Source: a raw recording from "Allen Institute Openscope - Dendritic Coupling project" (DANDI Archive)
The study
Awake, head-fixed mice free to run on a wheel watch Gabor-patch sequences or natural movies, whose habituated patterns are sometimes violated. Two depths of visual cortex are imaged at once to ask whether coupling between apical dendrites and cell bodies depends on how well visual input matches predictions.

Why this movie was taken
It is one of many sessions across mice, areas and layers. Female mouse 662470 (Rbp4-Cre;Camk2a-tTA;Ai93, 95 days), lateromedial visual area; GCaMP6f in layer 5 pyramidal neurons, brighter when calcium rises. Left: nominal 15 µm, aimed at apical dendrites. Right: nominal 352 µm, aimed at cell bodies. Bright cells may ghost at the same spot in the other panel. Gabor sequences run throughout (four 0.3 s images, 0.3 s blank, every 1.5 s); surprise sequences at 7.9-13.6, 25.9-30.1 and 45.4-48.1 s. Running, averaged per 2.5 s, was 0-5 cm/s, on and off. The clip lasts 50.18 s: 160 frames, about 0.31 s apart, each averaging 3 raw frames (9.5 Hz), so brief events are blurred. Motion-corrected and denoised; fixed contrast set separately per panel, gamma 0.7. Scale not recorded; orientation may be rotated or mirrored.

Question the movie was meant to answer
Does activity in either plane change over time, and does any change relate to regular or surprise sequences, to running, or to activity in the other plane?

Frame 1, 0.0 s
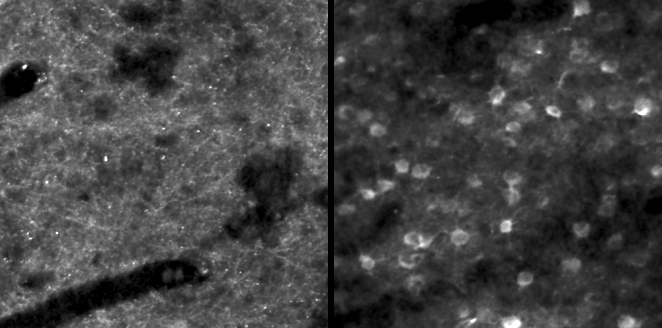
Layer 5 pyramidal neurons span the cortical depth: their cell bodies sit deep, while each sends an apical dendrite up to branch into a tuft near the surface. In other work, the basal dendrites near the soma mainly collect feedforward and local input, whereas the tuft receives much of the feedback from higher areas. Spikes propagating back up the dendrite, and calcium spikes started in the apical dendrite, can link the two compartments. The experiment asks whether that link shifts when a learned image sequence in this higher visual area is violated.

In the superficial plane, GCaMP6f fills a dense felt of fine processes and bright puncta, probably tuft branches cut at many angles, along with some axons. Blood vessels carry no indicator, so they interrupt it as dark gaps. In the deeper plane, scattered somata stand out, many as rings because GCaMP6f is largely kept out of the nucleus; short proximal dendrites leave a few of them.

A regular Gabor sequence is under way. Some somata are much brighter than others, but one frame cannot separate raised calcium from stronger expression or better focus. It serves as a baseline, and no dendrite can yet be assigned to a particular soma.

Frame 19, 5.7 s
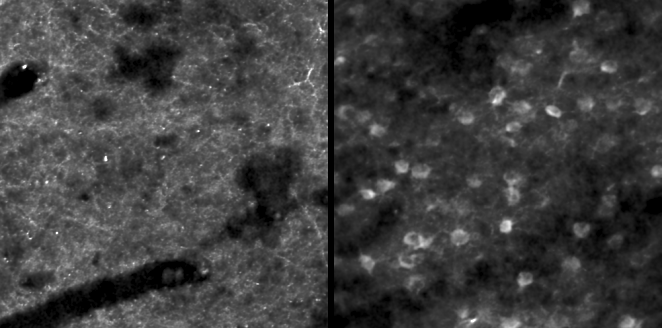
Individual layer 5 neurons raise calcium at different times during the regular sequences. The soma near the lateral edge of the deep plane, bright at the start, fades within a second, then brightens again at 1.6 s and around 3 s. Each return comes about 1 s into a 1.5 s sequence, so it may be answering a late image, though two returns are few. Another soma flares near 0.9 s and is back to baseline by 1.9 s, while one at the field's margin declines over several seconds. These changes probably reflect brief spike bursts, their decay stretched by GCaMP6f kinetics and calcium clearance. So part of the earlier difference in brightness was activity, although cells that stay bright may simply express more indicator.

In the superficial plane, a widespread set of processes flares abruptly at 5.0-5.4 s: a forked branch, a long branch along the field's edge and at least two shorter pieces. By 5.7 s only the fork and a few thin traces still stand out. Calcium filling whole segments at once suggests a dendritic or back-propagated spike rather than input to single spines. In layer 5 tufts of primary visual cortex most transients are tuft-wide, and almost all have a somatic partner [PMC6974354]. No soma in view brightens here, so the parent probably lies outside the field. No surprise has yet occurred.

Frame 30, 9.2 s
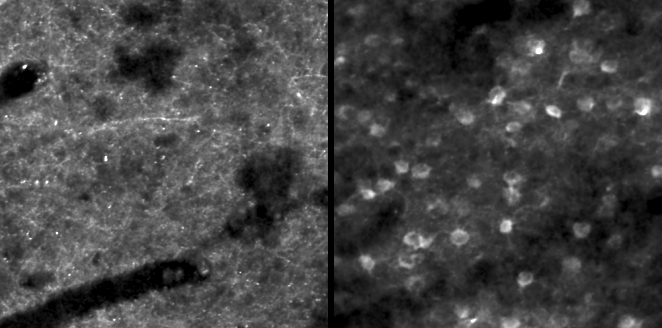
Layer 5 neurons keep firing one after another as the first surprise sequence begins, with no field-wide surge. Several start beforehand: a soma near the deep field's corner flares by 6.9 s, one of a touching pair and the edge soma follow by 7.6 s, and an elongated soma peaks at 7.9 s. At 8.5-8.8 s short branching processes beside a polygonal soma gain calcium, probably proximal dendrites. A row of superficial puncta and short segments rises with them. These sites lie far apart, so none is a ghost of another; they may be the proximal dendrites and tuft of one neuron whose soma sits just out of plane, though one coincidence is weak. By 9.2 s they are dimming, the edge soma flares again and a soma with a compact bright spot joins it. The edge soma's two bursts are one sequence apart. Because activity was already rising and the mouse is running at about 5 cm/s, these flares cannot be credited to surprise.

Elsewhere in the superficial plane, the forked branch loses most of its calcium by 6.3 s and partly regains it at 7.6 s. A long, thin process, dark at 8.5 s, brightens along its length by 9.2 s together with a hooked process, consistent with a regenerative dendritic or back-propagated spike, though an axon is possible.

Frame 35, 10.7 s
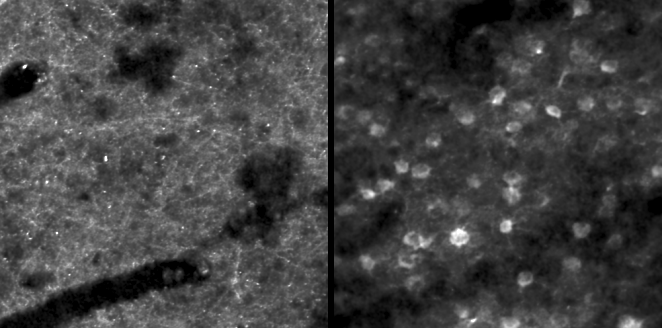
Activity during the first surprise sequence stays sparse and asynchronous: brief bursts in different layer 5 neurons, with no field-wide rise. The edge soma fades sharply by 9.5 s as the compact-spot neuron peaks across its whole soma, then loses most of that signal by 9.8 s, leaving mainly the spot. A fainter soma brightens briefly alongside it. A soma at the deep margin flares at 10.4 s, and by 10.7 s a different one, dim just one frame earlier, has flared strongly, probably from a spike burst.

In the superficial plane, the long process peaks at 9.5 s together with the hooked process and a shorter segment, in the same frame as the compact-spot soma, then nearly all are dark by 10.1 s. They could be that neuron's tuft, but one coincidence cannot separate this from shared input. Thin processes clear calcium quickly because of their large surface-to-volume ratio. A small superficial patch matching the flaring soma's position is probably its ghost. At 10.7 s another fine branch brightens with the new somatic flare; again a single coincidence cannot establish that they belong to one cell.

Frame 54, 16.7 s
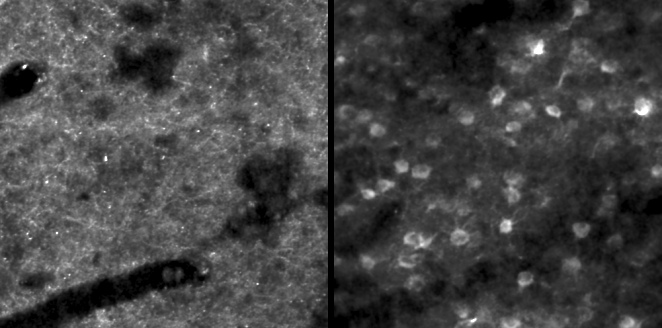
Layer 5 activity stays sparse as the surprise block ends and regular sequences resume. The soma that flared at 10.7 s is near baseline by 11.7 s, and the fine superficial branch that brightened with it is dark by then too; their shared time course makes a common cell more plausible, but does not prove it.

At 12.6 s, still during surprise, the forked branch and its neighbour at the superficial field's edge flare again, as they did at 5.0-5.4 s, but this time without the long branch and again with no matching soma. Either a smaller event engaged only part of one tuft, or the earlier set included more than one cell. They are dim by 13.3 s. At 13.6 s the edge soma flares with a small compact structure in the deep plane, probably part of a soma or a dendrite; both have faded by 14.8 s.

At 16.4-16.7 s the compact-spot neuron and the edge soma flare together, probably from spike bursts. The edge soma's bursts at 13.6 and 16.4-16.7 s both come about 1 s into a sequence, one surprising and one regular, so it seems to follow the position in the sequence more than its predictability. A faint superficial patch at the compact-spot neuron's position is probably its ghost.

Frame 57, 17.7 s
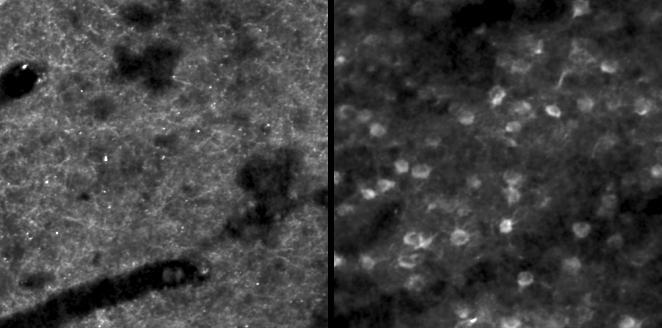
The two layer 5 neurons that flared together are now clearing calcium, with no sign of a second burst. Their somata decline almost in step: each loses roughly two fifths to half of its extra signal by 17.0 s and about three quarters by 17.4 s. The compact-spot neuron is left mainly with its spot, which dims more slowly, and the edge soma with a bright crescent, probably its thickest cytoplasm beside the nucleus. Similar decay suggests bursts that ended at about the same time.

In the superficial plane, the faint patch matching the compact-spot neuron fades with it, which supports a ghost. No tuft branch clearly brightens. The long and hooked processes that peaked with this neuron at 9.5 s stay dark after an equally bright somatic flare, so they may not be its tuft, or the spikes may have failed to invade it this time.

Two partly visible structures at the opposite deep margin brighten abruptly at 17.7 s. Each keeps its position and outline as it brightens, and nearby cells do not shift, so these are probably calcium rises in two more neurons.

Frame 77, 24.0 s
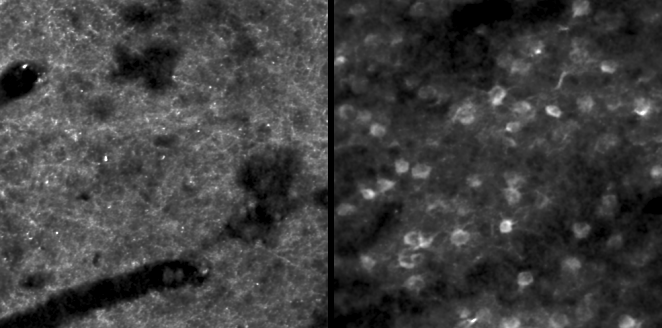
Layer 5 firing is mostly quiet for several seconds of regular sequences while the mouse stands still, then resumes in a few neurons. The two marginal structures fade over about a second after 17.7 s, as calcium transients do. A short curved process, probably a dendrite, gains a little calcium at 18.3-18.6 s, while most somata hold steady.

The polygonal soma flares strongly at 22.4 s and is back to baseline by 23.0 s, consistent with a brief spike burst. The superficial puncta that rose at 8.8 s with the processes beside it stay dark, so either those processes belong to another neuron or this burst did not reach the tuft. A smaller soma beside the dark vessel-like gap brightens at 23.0 s and has faded by 23.7 s.

At 24.0 s, calcium is raised again in the compact-spot neuron, mainly in its spot, and in the edge soma, once more about 1 s into a sequence. Their repeated pairing could reflect a shared response to the same image, but the rises are modest. A larger ring with fine processes also appears around a formerly compact soma, perhaps an overlapping neuron becoming active. The superficial plane shows only slight changes in thin branches.

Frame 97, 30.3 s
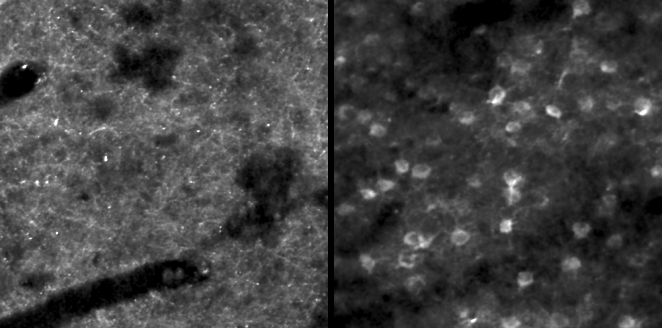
Layer 5 activity continues as sparse, staggered bursts through the second surprise, without a field-wide surge. Two somata flare in turn at 24.9 and 25.2 s, before the surprise starts. At 25.9-26.2 s, just at onset, a soma at the deep field's margin and the short curved process that rose weakly at 18.6 s carry strong calcium; the process is near baseline by 27.1 s. Another soma flares at 28.1-28.4 s as a branch at the superficial margin rises and falls with it, a candidate for one cell, though no path links them.

From 29.0 s a curved superficial process and several puncta and short segments gain calcium together, peak at 30.0 s and are falling by 30.3 s. They are the pieces that rose at 8.8 s, and the branching processes beside the polygonal soma rise with them again. A second joint event strengthens the case for one neuron with its soma just out of plane. Both events fell within surprise sequences, but this one came about 3 s after onset, and two are too few to tie it to surprise.

The edge soma bursts at 28.4-28.7 and again at 30.0 s, one sequence apart, without a comparable rise in the compact-spot neuron, which weakens their apparent pairing. A stacked pair brightens at 30.0-30.3 s.

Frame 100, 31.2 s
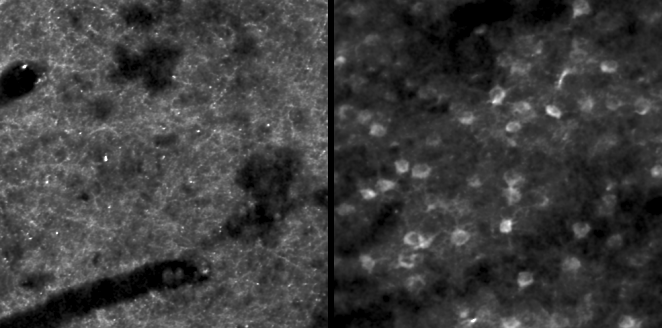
Layer 5 neurons that were active at the end of the second surprise now clear their calcium under regular input, while a different cell's process takes its turn. The edge soma dims steadily until mainly its crescent remains by 30.9 s. The stacked pair loses most of its extra signal by 30.6 s, consistent with a brief burst that has ended.

In the superficial plane, the curved process and the separate puncta fade together, mostly by 30.6 s, and the deep branching processes beside the polygonal soma fade on the same course. Having also risen together, these pieces look more like parts of one neuron, though shared input remains possible. The edge soma and the stacked pair decline over the same time, but their rises match the superficial pieces less closely.

Meanwhile, the short curved process in the deep plane regains calcium at 30.6 s, peaks along its length at 30.9 s and is falling by 31.2 s. No neighbouring soma flares with it, so it is probably a dendrite of a neuron whose soma lies outside this plane, carrying a back-propagated or dendritic spike.

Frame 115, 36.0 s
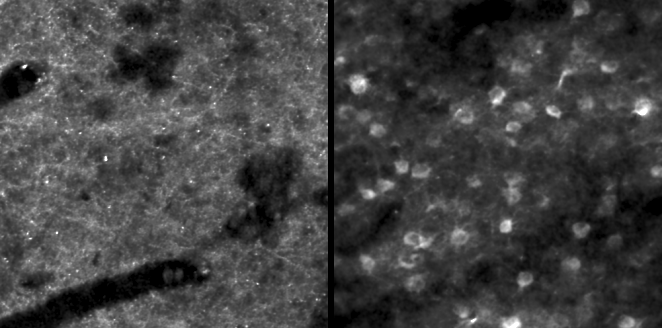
Layer 5 neurons keep firing in staggered bursts under regular sequences, so strong responses clearly do not require surprise. After a lull, the polygonal soma, a small structure beside the dark vessel-like gap and the soma near the deep field's corner rise together and peak at 33.1 s, fading over the next second. The superficial pieces that twice rose with the processes beside the polygonal soma stay dark, so that soma is probably not their parent. A soma at the field's margin flares in turn at 34.1 s, dimming by 35.0 s.

The short curved process regains calcium at 34.7 s, reaches its strongest level so far at 35.0 s and declines to 36.0 s. Again no neighbouring soma joins it, which strengthens the idea of a dendrite whose parent lies out of plane. A few scattered superficial puncta brighten only at 34.7-35.0 s; they could belong to the same cell, but the link is a single coincidence.

At 35.7 s a soma almost invisible beforehand flares, and at 36.0 s the widely separated edge soma follows, again about 1 s into a sequence. Low resting calcium or out-of-focus position may have hidden the first, so silent cells are easily missed here. The superficial plane shows no clear branch matching either.

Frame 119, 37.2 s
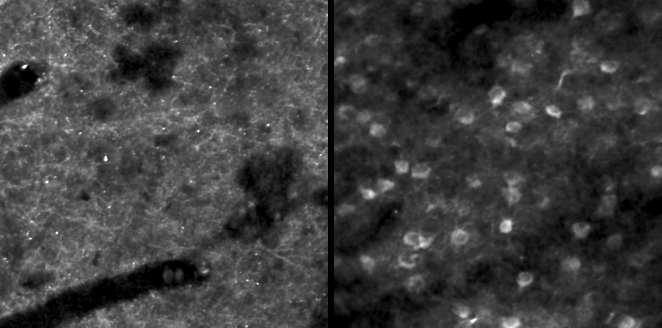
A tuft-like process in the superficial plane has a brief calcium event of its own, while the two layer 5 neurons that flared at 35.7 and 36.0 s clear theirs. The process begins to brighten at 36.3 s and peaks at 36.6 s as a tapering, branching segment. A pair of puncta and a thin process farther off brighten with it. All fade sharply by 36.9 s, and little is left at 37.2 s. This synchrony over separated pieces suggests a dendritic spike or back-propagated spikes in one tuft, though shared input or axons remain possible. No deep cell flares at the matching position, so a ghost is unlikely.

The first soma is already much dimmer at 36.3 s; the edge soma stays bright, shrinks to a small spot by 36.6 s, then fades. A soma at the deep margin, rising since 36.0 s, peaks at 36.3 s and declines more slowly. Back-propagation takes milliseconds, so the process's later peak argues against the first two bursts as its cause, unless firing continued. The marginal soma overlaps its rise better, but one coincidence is weak. Regular sequences were running, so no surprise was needed.

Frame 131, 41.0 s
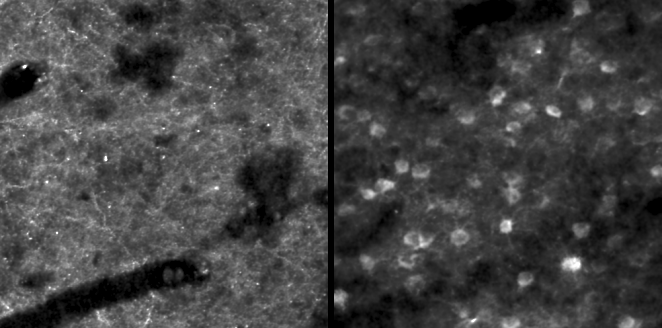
Layer 5 neurons stay quiet through about three seconds of regular sequences, when the mouse is mostly still, then several raise calcium close together across both planes as it runs again. Until 40.4 s most somata hold steady. At 40.7-41.0 s one previously moderate soma flares across its whole body, probably from a strong spike burst; it is the soma that flared at 28.4 s. A second flares at the field's margin, the compact-spot neuron brightens mainly in its spot, and another marginal soma gains a little.

The branch at the superficial margin that rose with this soma at 28.4 s rises with it again, peaking in the same frame. Repeating in a surprise and a regular sequence, the match makes them a good candidate for one neuron's soma and tuft, although no path joins them. Thin processes in separate parts of the superficial field, including a branched one just visible at 40.4 s, gain calcium too. Their wide scatter suggests several tufts or axons, perhaps sharing input or a change in arousal linked to running, rather than one neuron. Surprise is not the cause, as the next one has yet to begin.

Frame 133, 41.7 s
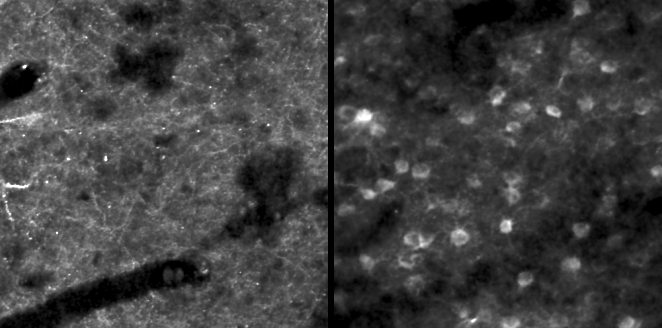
A layer 5 neuron and several superficial branches raise calcium strongly together, a clear candidate for a soma and its own tuft. The soma, near the deep field's edge, is at most slightly raised at 41.3 s; by 41.7 s it is among the brightest in view, with short proximal dendrites visible, probably after a strong spike burst. At least three branch segments at the corresponding edge of the superficial plane light up along their lengths, as expected if spikes back-propagated into the tuft or a dendritic calcium spike drove the burst. The branches have already made about a quarter of their rise at 41.3 s, when the soma has made less than a tenth. Dendritic initiation would do this, but thin branches can also raise the indicator faster, and one frame is too coarse to decide. A ghost may add haze where one branch overlies the soma, but cannot explain elongated branches elsewhere. The trunk is unseen, so shared input remains possible.

The soma that flared at 41.0 s has lost most of its calcium by 41.3 s, along with the marginal soma and several scattered superficial processes. Regular sequences were running, so surprise was not needed.

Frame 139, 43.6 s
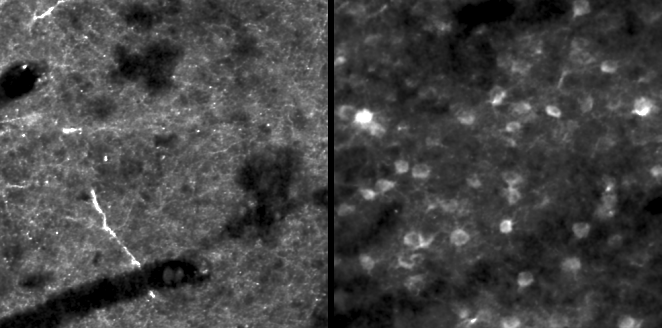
The candidate soma and tuft branches fire together a second time, which strengthens the case that they belong to one layer 5 neuron. By 42.3 s the branches have cleared most of their calcium while the soma still keeps nearly half. At 42.9 s the soma flares beyond its earlier peak, and the same edge branches light up with it. The branches fall from 43.2 s and are mostly dark by 43.6 s while the soma stays intensely bright, so its ghost cannot explain them; thin branches probably clear calcium faster.

A second set of branches joins only this larger burst: a long process reaching the large vessel, with an aligned segment beyond the vessel, a short segment and a corner branch. They begin at 42.9 s, peak around 43.2-43.6 s and were dark throughout the 41.7 s burst. They may be more distant branches of the same tuft that need stronger firing, or another neuron's tuft. Faint deep marks matching the last two are probably ghosts.

Another deep soma rises from 42.3 s and peaks at 42.9 s, and the edge soma flares at 43.6 s, about 1 s into its sequence. Regular sequences continue, so surprise is not the trigger; the mouse is running at about 5 cm/s.

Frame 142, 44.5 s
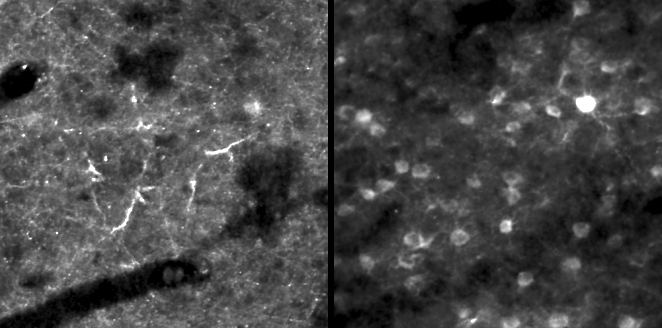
A layer 5 neuron and a widespread set of superficial branches now raise calcium together, a second strong candidate for one cell firing in both soma and tuft. At 44.2 s the soma, until then a faint ring, is slightly raised, while several branch segments just become visible. By 44.5 s it is the brightest cell in view, with fine proximal dendrites showing, and at least five segments, some forked, are bright along their lengths. This stepwise rise suggests a sustained burst that engages the tuft, through back-propagation or a dendritic calcium spike; their order cannot be resolved. The diffuse superficial patch at the soma's position is probably its ghost, but the branches lie elsewhere. With the trunk unseen, several tufts sharing input remain possible.

The earlier long process loses most of its calcium by 44.2 s, and the first candidate soma and the opposite marginal soma dim too, so different neurons are taking turns. The next surprise has not begun.

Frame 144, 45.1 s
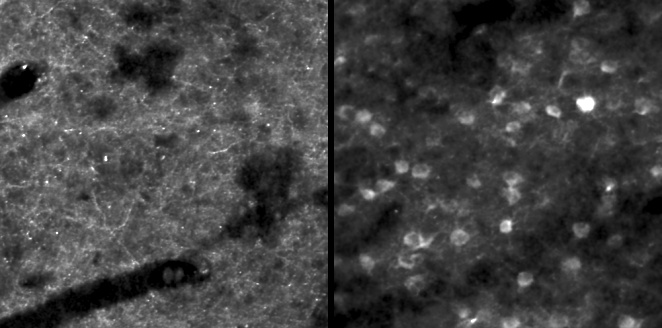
The second candidate neuron's burst has ended, and the superficial branches clear their calcium together well before its soma does. All the segments dim by 44.8 s, when the soma is still at full brightness with its proximal dendrites showing. By 45.1 s only faint traces of the longest branches remain, the proximal dendrites have nearly vanished, and the soma has shrunk slightly but stays brightest in view. Faster clearance from thin processes probably explains the difference, so it need not mean that the soma kept firing after its tuft stopped. The soma saturates the display, hiding its early decline; its superficial ghost fades markedly by 45.1 s, suggesting that it too is losing calcium.

Shared rise and fall across scattered segments strengthens the one-tuft reading, though common input to several tufts remains possible. A small spot near the deep field's margin brightens by 45.1 s, perhaps another cell or dendrite becoming active. The third surprise is still about 0.3 s away, so this whole event precedes it.

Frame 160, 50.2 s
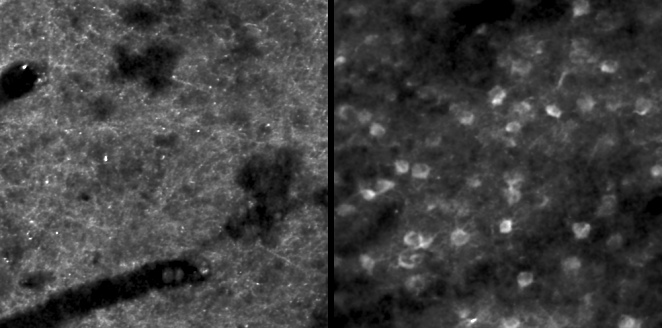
Layer 5 firing stays sparse through the third surprise, while a recurring set of dendrites lights up once more. The second candidate neuron clears most of its calcium by 46.1 s and is a moderate ring by 46.7 s.

The superficial puncta and short segments that rose at 8.8 and 30.0 s begin at 46.1 s, peak at 46.4 s and are almost gone by 47.0 s, and the branching processes beside the polygonal soma rise with them for a third time. They are now a strong candidate for the proximal dendrites and tuft of one neuron with its soma just out of plane. All three events fell in surprise sequences and none in regular ones. Three events, noticed afterwards and two of them during fast running, cannot show that surprise drives the cell.

The edge soma bursts at 46.4-46.7 s and again at 48.0 s, each about 1 s into a sequence; the compact-spot neuron gains only a little at 46.7 s, mostly in its spot. A curved superficial branch that joined the widespread event at 5.0 s flares alone at 48.6 s, after surprise, and is gone by 49.2 s. It may have had a local dendritic event, or belong to a different cell from the others. One deep soma brightens modestly at 50.2 s. Across three surprises, no shared surge appears in either plane.

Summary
Layer 5 pyramidal neurons combine input near the soma with input to an apical tuft near the surface; back-propagating spikes and dendritic calcium spikes can link the two. Here, GCaMP6f shows sparse, staggered calcium transients in different somata on a mostly steady background, each usually fading within about a second, as expected from brief spike bursts. One neuron at the deep field's edge fires again and again, nearly always about 1 s into the 1.5 s Gabor sequence.

Superficial processes light up in brief, branch-length events, some with no visible somatic partner (5.0-5.4, 36.6, 48.6 s). Others repeat with the same deep structure: a set of puncta and short branches with processes beside the polygonal soma (8.8, 30.0, 46.4 s), a marginal branch with one soma (28.4, 41.0 s), and edge branches with another (41.7, 42.9 s). A further soma flares with at least five segments at 44.5 s. Branches dim before these last two somata. By 50.2 s both planes are near their starting state.

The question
Activity clearly changes over time in both planes, in individual cells and processes, without a lasting shift.

Regular sequences: the edge neuron's calcium rises cluster near 1 s into the sequence, whether surprising or regular, so it probably answers a late image or its position in the order. The superficial felt carries a faint rhythm at the same period.

Surprise: no shared surge accompanies any block (7.9-13.6, 25.9-30.1, 45.4-48.1 s). The edge neuron fires in six of nine surprise sequences and seven of 24 regular ones, which chance could produce. One dendritic set fires once in each surprise block and never between them, but three events picked out afterwards are weak evidence. In a recording of the same field three days later, the same set lit up during an ordinary forward movie, so surprise is not required.

Running: calcium in both planes is higher in faster 2.5 s windows (correlation about 0.7 over 20 windows), with few events while the mouse stands still. This could reflect arousal or, partly, slight focus changes. Running was fast at 7.5-10 and 42.5-47.5 s, so it is confounded with two of the surprise-block events.

Other plane: several deep structures and superficial branches repeatedly rise together. Two of these sets and the 44.5 s pair did so again three days later. This supports soma-tuft coupling within single neurons, as reported in primary visual cortex [PMC6974354], although no trunk is traced. Whether prediction changes coupling cannot be judged from so few events.

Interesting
1. A soma can fire without its tuft, or recruit it only in part. The edge branches joined both bursts of their candidate soma, but a second branch set joined only the larger one (42.9 s). Stronger bursts may invade more of one tuft; alternatively, the second set belongs to another cell. In other work, about 40% of somatic events fade before the tuft [PMC6974354]. Sparse labelling with volumetric imaging would trace the branches.

2. Superficial branches began to rise one frame before their candidate somata (41.3, 44.2, 46.1 s) and cleared earlier. Dendritic initiation or faster indicator kinetics in thin branches could explain the lead; saturation and averaging limit the comparison, so confidence is low. Faster raw imaging or voltage imaging would separate these.

3. A short curved deep process gained calcium around 18.6, 26.2, 30.9 and 35.0 s with no neighbouring soma joining it. It is probably a dendrite of an out-of-plane neuron, with moderate confidence. Imaging a volume around it could find its soma.

4. Prominent superficial events clustered around 41-44.5 s, as the mouse began to run again. Arousal or shared feedback may favour tuft events; confidence is low from one cluster. Comparing event rates with pupil size and running across the session, then silencing feedback axons, would test it.

